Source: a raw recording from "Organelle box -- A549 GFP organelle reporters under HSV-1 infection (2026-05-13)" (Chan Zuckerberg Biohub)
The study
Live A549 human lung adenocarcinoma cells, each well carrying one GFP-tagged organelle marker, were left uninfected or given mCherry-tagged herpes simplex virus 1 (HSV-1) at MOI 3 and imaged on a spinning-disk confocal every 3 hours.

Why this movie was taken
It is one of 16 infected fields (well B2) filmed with the GOLGA2 marker; 9 uninfected fields (well A2) are the control. The collection records organelles, cell shape, virus signal and nuclei together; this field was not chosen for what it shows. Four panels of one field: top left, GFP-GOLGA2 (Golgi apparatus), a maximum projection that may not span the cells' whole depth; top right, label-free phase reconstructed from brightfield, one plane; bottom left, the virus's mCherry, which fills infected cells, one plane; bottom right, Hoechst (DNA), one plane. Eight frames, at 0, 3, 6, 9, 12, 15, 18 and 21 h after virus was added; 0.352 µm per pixel. Fluorescence is shown at fixed contrast with gamma 0.7, and the brightest parts can saturate. Bleaching, drift and focus are uncorrected. Cells can move, divide or detach unseen between frames. Fields of one well may overlap and are not independent replicates.

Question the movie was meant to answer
Do the Golgi marker, cell shape, virus mCherry and nuclei change over 21 h after virus is added, and if so when and in which cells, compared with uninfected fields?

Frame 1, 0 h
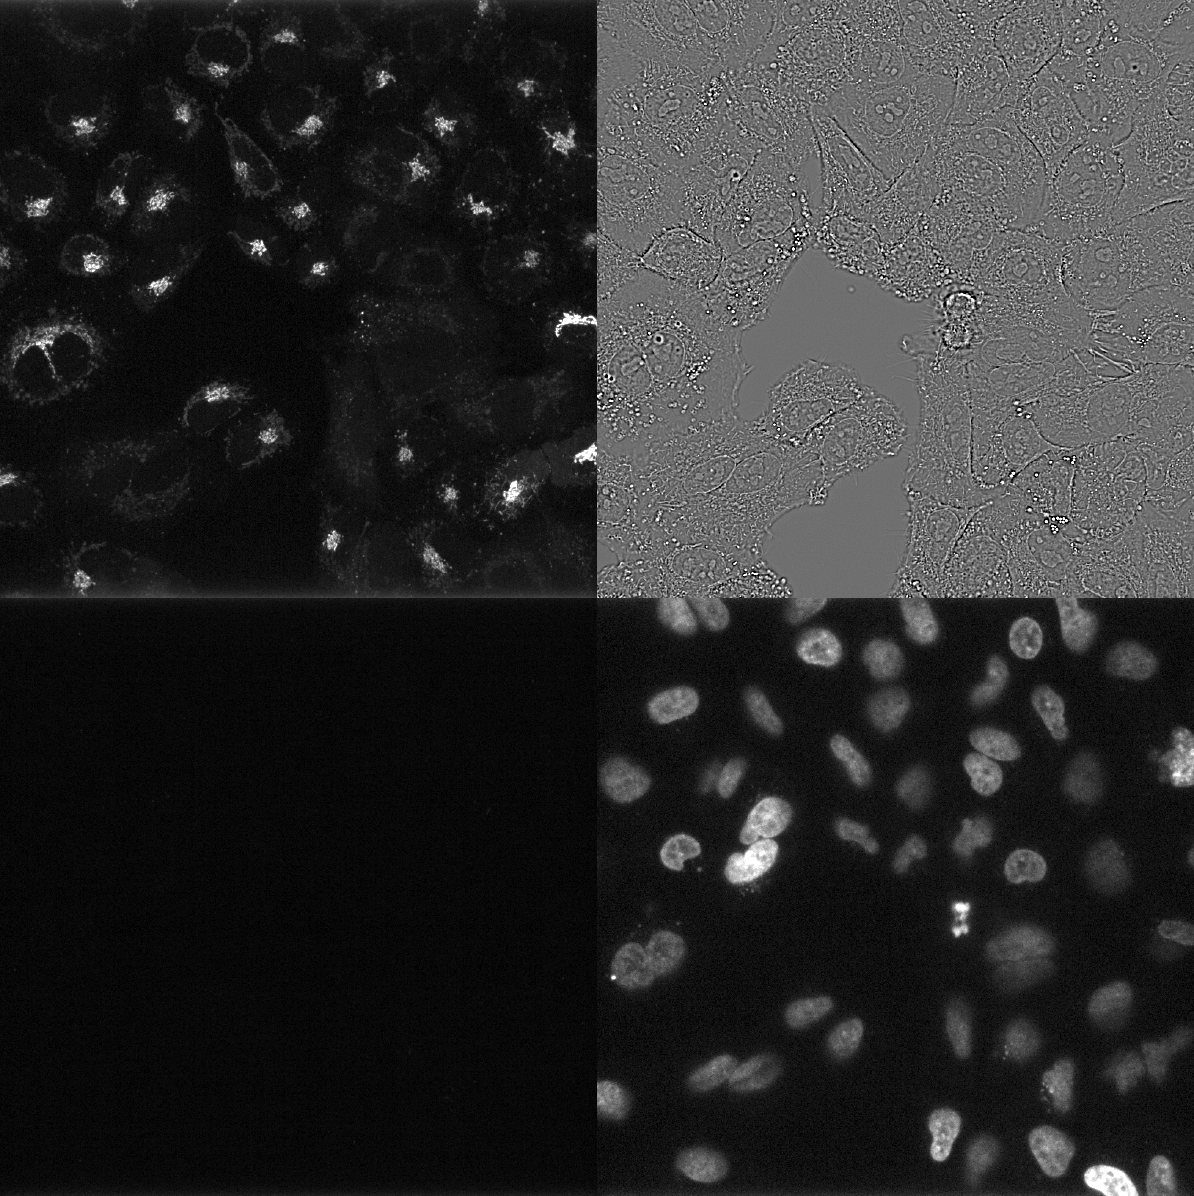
These A549 lung epithelial cells are at their pre-expression baseline, with the secretory pathway in its normal interphase arrangement. GOLGA2 (GM130) is a cis-Golgi matrix protein that helps tether incoming vesicles and link stacks into a ribbon, which microtubules and dynein normally hold near the centrosome. In most brightly labelled cells here, GFP-GOLGA2 forms one compact, knotted cluster beside the nucleus. Reporter level varies widely, so faint cells do not necessarily lack a Golgi. One large cell with two adjoining nuclei has a Golgi that arcs around both and runs between them.

The cells lie flat and spread in a nearly continuous sheet around an open gap. Most nuclei are smooth ovals, though some are lobed or indented, a variation that precedes any viral effect. At the gap's edge a rounded cell is finishing mitosis, its two condensed chromatin masses separated; only faint GOLGA2 puncta lie there, consistent with mitotic Golgi dispersal or simply weak expression.

No cell has detectable virus mCherry, as expected before incoming HSV-1 genomes reach nuclei and are expressed. In other work, HSV-1 replicates in the nucleus, uses Golgi-derived membranes for envelopment, and fragments the Golgi; the experiment asks whether and when that happens here.

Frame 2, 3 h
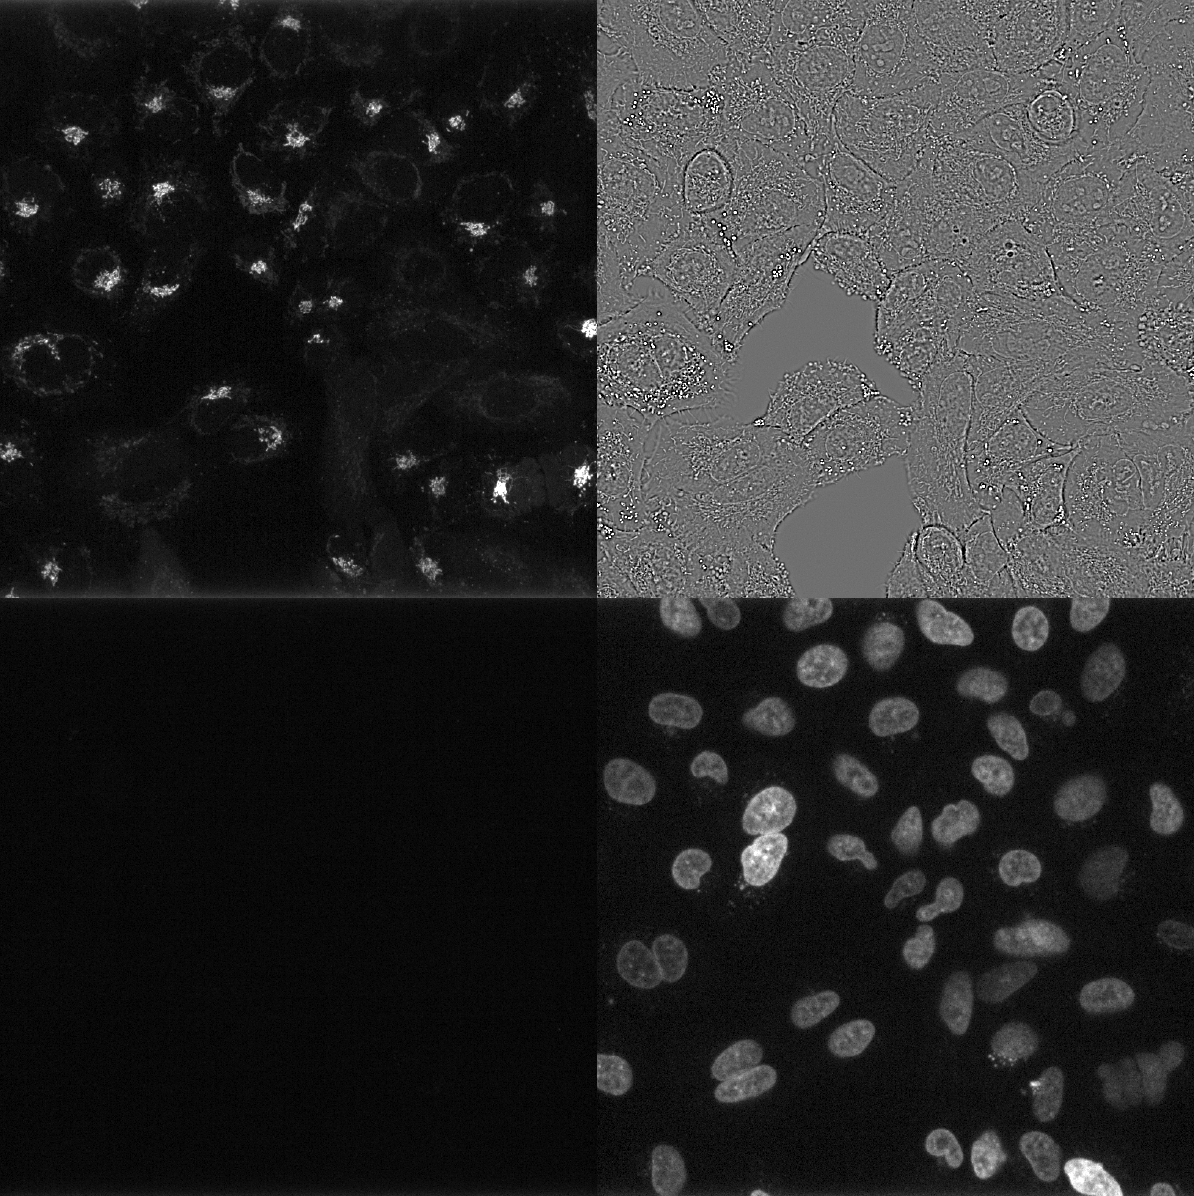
The Golgi is still organized as an interphase organelle 3 h after virus addition, and virus mCherry remains undetectable. This does not show that the cells are uninfected: early viral gene expression could already be under way, while fluorescence requires reporter expression and maturation.

The dividing cell at the gap margin has left mitosis, and its condensed chromatin masses have been replaced by interphase nuclei. Small, compact GOLGA2 clusters now lie among the nuclei there. Two probably belong to the daughters, suggesting Golgi reassembly after division, although the 3 h step makes pairing uncertain.

Neighbouring cells have spread into the gap and narrowed its upper part. Three other cells are now rounded, but their nuclei are uncondensed and their Golgi compact, so they are not in metaphase; recent division or weakened adhesion could explain this. One has a small satellite DNA body, perhaps a micronucleus. The binucleate cell keeps its Golgi around both nuclei. Sharper nuclear texture probably reflects focus, not viral chromatin remodelling.

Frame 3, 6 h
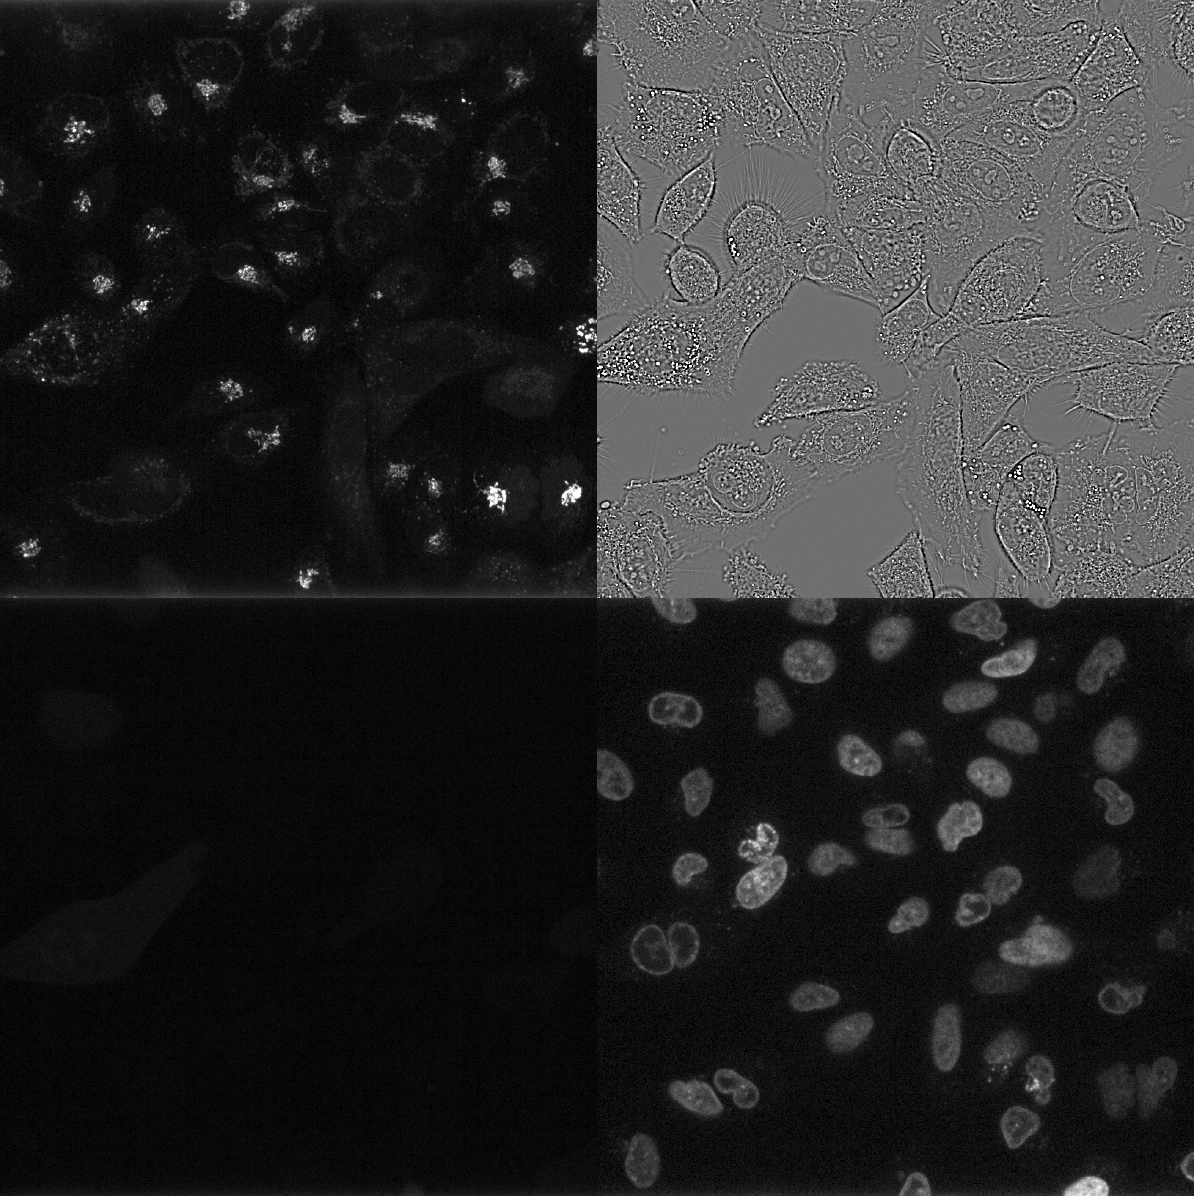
HSV-1 gene expression has become detectable in a few cells. mCherry is faint and about equally bright in the large binucleate cell and the upper-left cell, and weaker in one beside the central gap and one at the field's edge. In the binucleate cell it runs on without a step through the adjoining tapered region, which holds a third nucleus and its own compact Golgi. An even level across former neighbours favours early fusion over two infected cells merely touching.

Nuclei are changing at the same time. Both nuclei of the binucleate cell, and that of the upper-left cell, now have dim interiors and a thin DNA rim. This fits HSV-1 replication compartments pushing host chromatin to the nuclear edge, a process that begins around this hour in other cells (PMC6832731). A few other nuclei are similarly hollow or clumped without clear mCherry, so infection may precede visible reporter, though stress could contribute.

The binucleate cell's perinuclear Golgi has broken into scattered GOLGA2 puncta, and the edge cell's has swollen into separate blobs, while most neighbours, and the upper-left cell, keep a clustered Golgi. Here chromatin remodelling does not require full Golgi dispersal.

Cells are also retracting: gaps have opened in the sheet, and one rounding cell with clumped chromatin trails retraction fibres. Uninfected cells spread over the same hours, so virus-weakened adhesion is probable.

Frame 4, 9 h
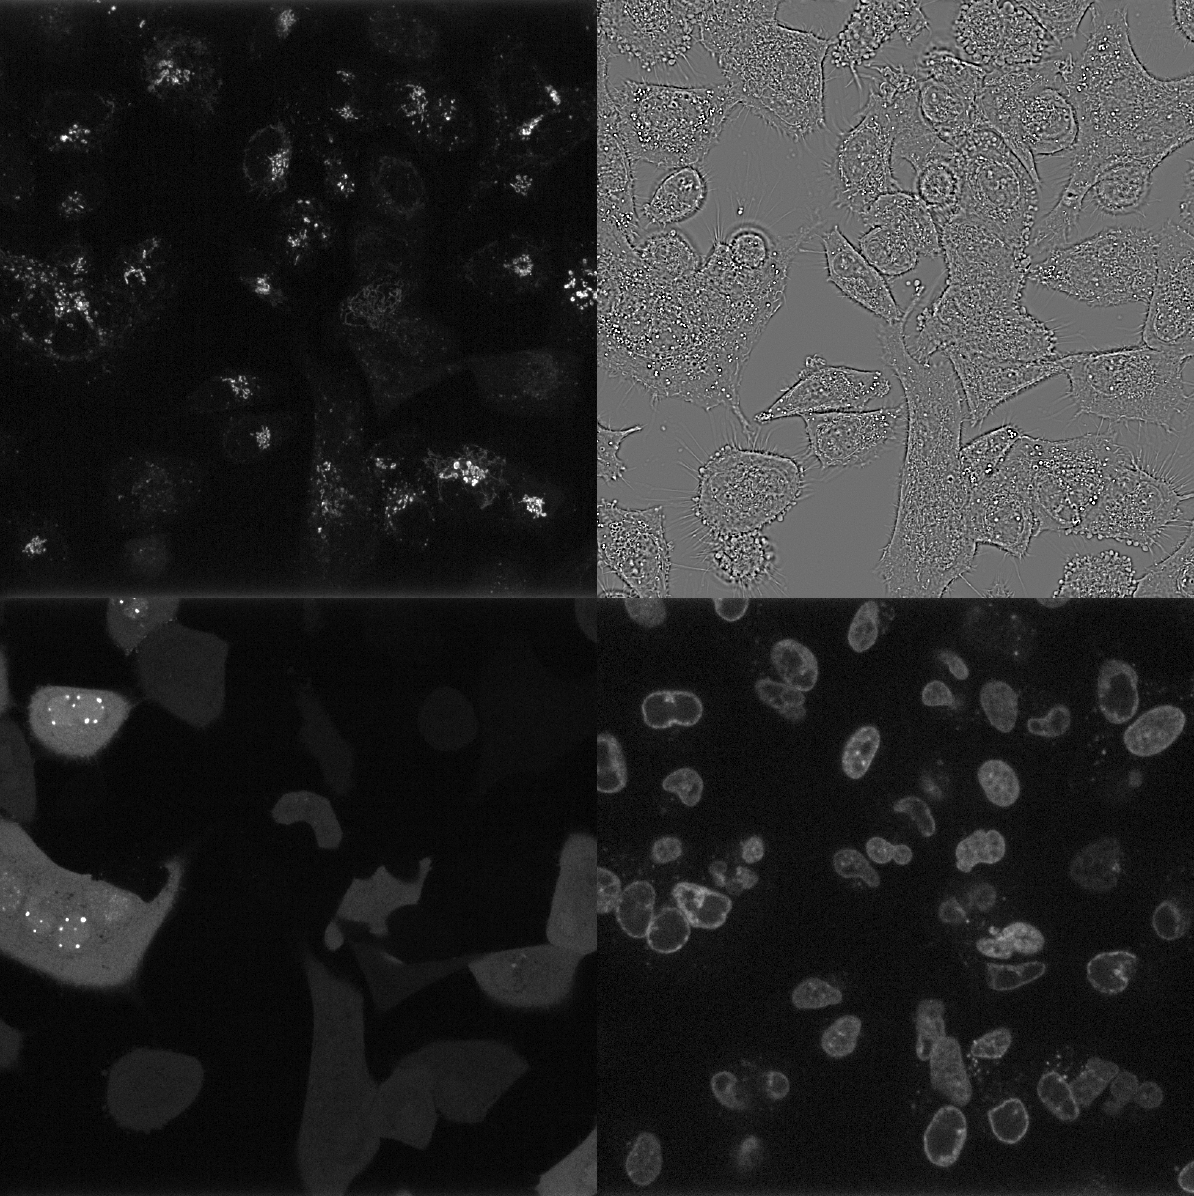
Viral expression has moved from first detection to broad, uneven spread: well over a dozen cells, nearly half of those in view, now contain mCherry. It is brightest in the upper-left cell and the large binucleate cell, both positive at 6 h, and now forms sharp foci inside their DNA-rimmed nuclei. These may be replication or assembly sites, depending on what the tag is fused to.

The former binucleate cell now appears to be a syncytium. Continuous mCherry surrounds at least four nuclei. Two carry large discrete foci, while the others are finely granular, so nuclei sharing one cytoplasm are not in the same state. This supports the fusion suggested at 6 h, probably driven by viral glycoproteins. Small rounded cells on its edge remain dark. A cluster of small DNA bodies beside one of them could be micronuclei of a living cell or remains of a dead one.

GOLGA2 has regathered into clusters of puncta between the syncytial nuclei, possibly adding fused partners' Golgi. Elsewhere it is scattered in a long mCherry-positive cell and swollen in several others, yet loosely clustered in the bright upper-left cell. Several mCherry-dark cells beside the gap keep compact Golgi, so disruption generally accompanies infection without tracking reporter brightness.

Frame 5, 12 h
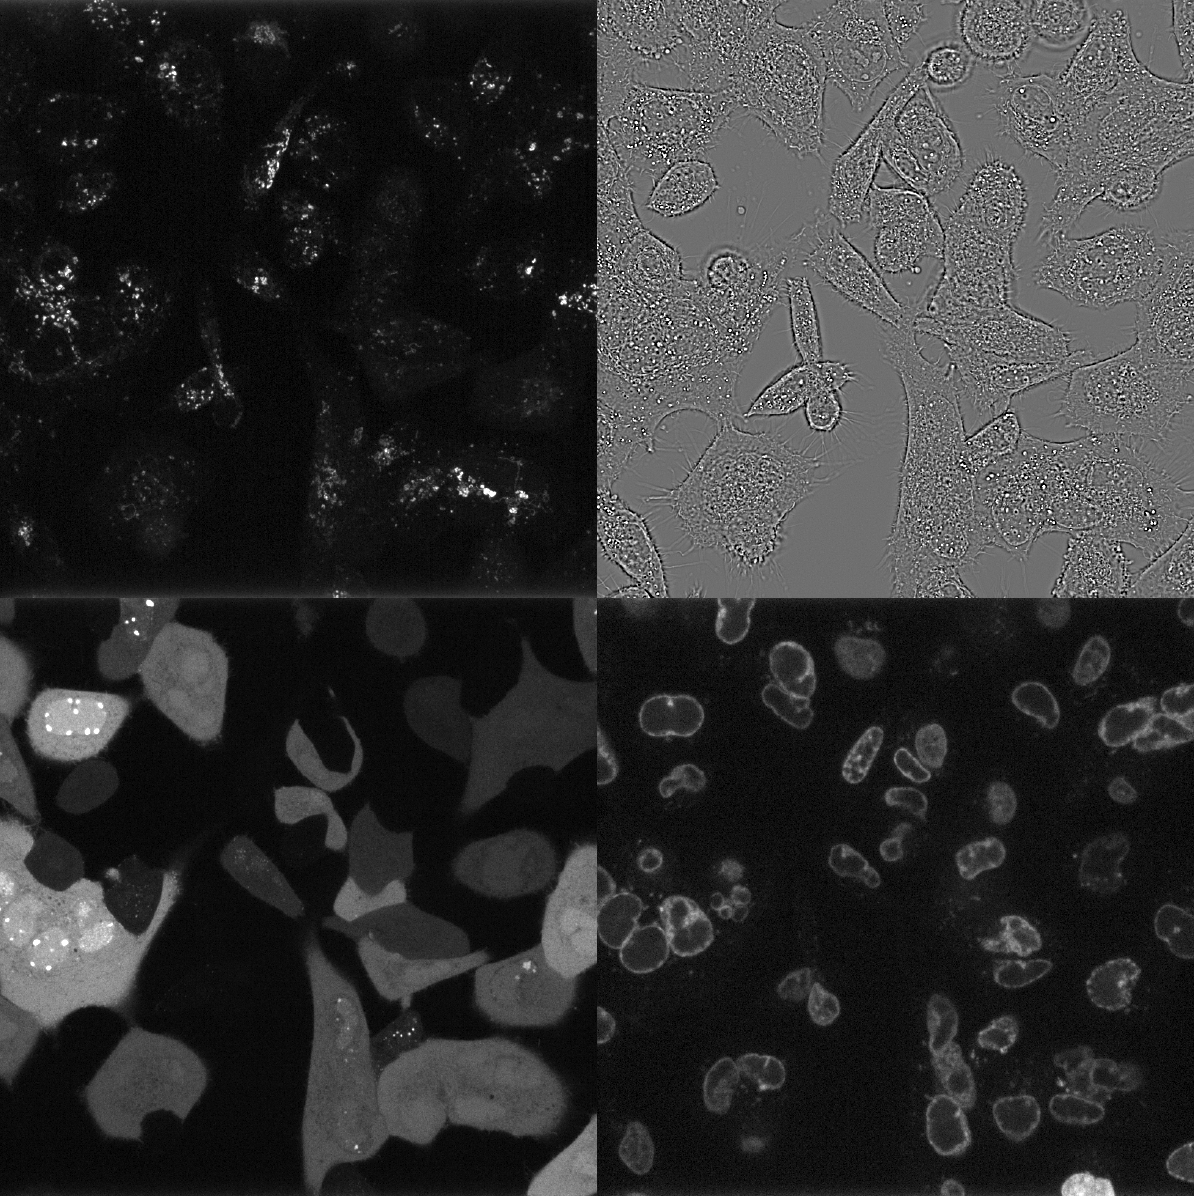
Infection has moved from patchy first expression to late-stage remodelling across most of the field. mCherry has brightened in cells already positive and appeared in many that were dark. In the upper-left cell the nuclear foci have enlarged at the DNA rim, and more of the syncytium's nuclei are now mCherry-rich, supporting later infection or protein exchange through shared cytoplasm. One small dim cell already has several nuclear foci, so foci do not simply follow total expression.

About two thirds of nuclei now have hollow interiors and DNA rims. The Golgi has followed in many cells: GOLGA2 in the upper-left cell, clustered at 9 h, is now separate puncta, although the syncytium still holds a large group of puncta between its nuclei. Nuclear remodelling preceded Golgi dispersal in the upper-left cell.

Sharp mCherry steps show that most neighbours remain unfused, including two dim cells indenting the syncytium. The small DNA bodies seen at 9 h lie inside one of these and now have rims of their own, so they are micronuclei of an attached cell rather than debris. Continuous signal and coalescing GOLGA2 clusters suggest a second fusion at lower right. Several mCherry-dark cells have narrowed. The spindle-shaped one above the gap keeps a stretched, nearly continuous Golgi, while one in the gap already has scattered puncta, so dispersal can precede visible reporter.

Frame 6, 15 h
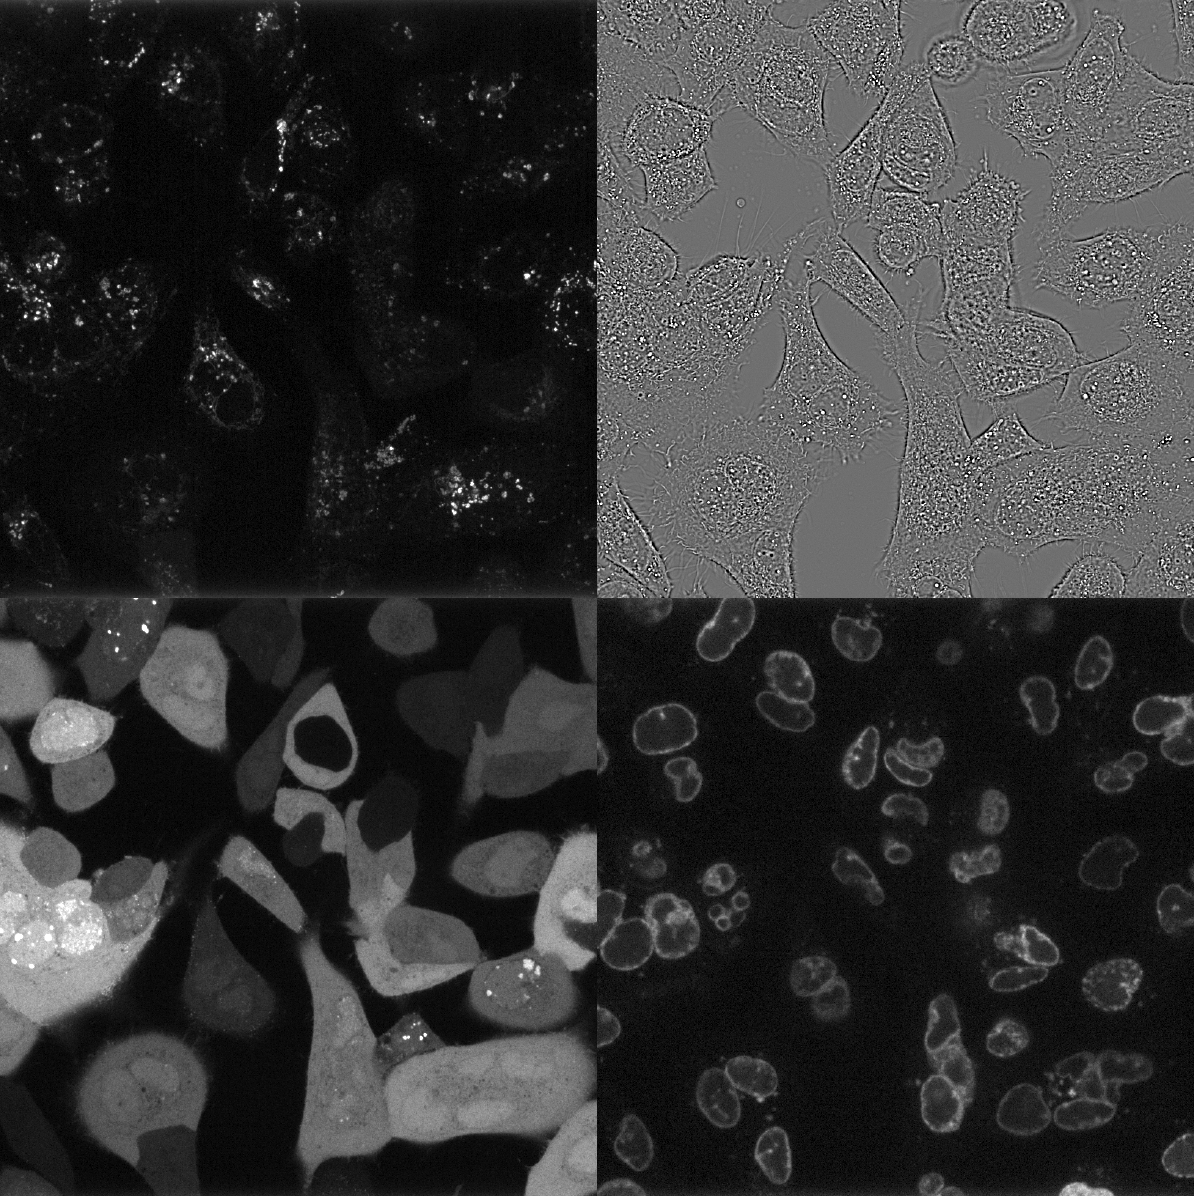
Late infection is now reorganizing the nuclei. In the upper-left cell, discrete mCherry foci have given way to dense granules filling the interior, probably as replication or assembly sites multiply and merge, and the cell has begun to round up. The syncytium does not follow one course: its two focus-bearing nuclei keep their large peripheral foci, while neighbouring nuclei, granular from the start, have become densely filled. The small dim cell also keeps separate foci, so nuclei remain out of step even in shared cytoplasm. The syncytium's large GOLGA2 group is now breaking apart.

Several formerly dark cells now express mCherry weakly. The narrow cells in the central gap have been replaced by one broad, dim mCherry-positive cell with two abutting nuclei and scattered GOLGA2 around them. Fusion followed by spreading is plausible, though overlap is not excluded; either way, their 12 h narrowing was not progressive retraction. The spindle-shaped cell is also weakly positive, and its Golgi is reduced to a thin strand and puncta.

Against its side, a mCherry-positive crescent has closed around a dark cell that keeps its own nucleus and GOLGA2, while the crescent cell's own nucleus is bent alongside. This suggests cell-in-cell enclosure or deep indentation, and excludes free cytoplasmic mixing. The micronucleated cell indenting the syncytium is now intermediate in brightness but still bounded.

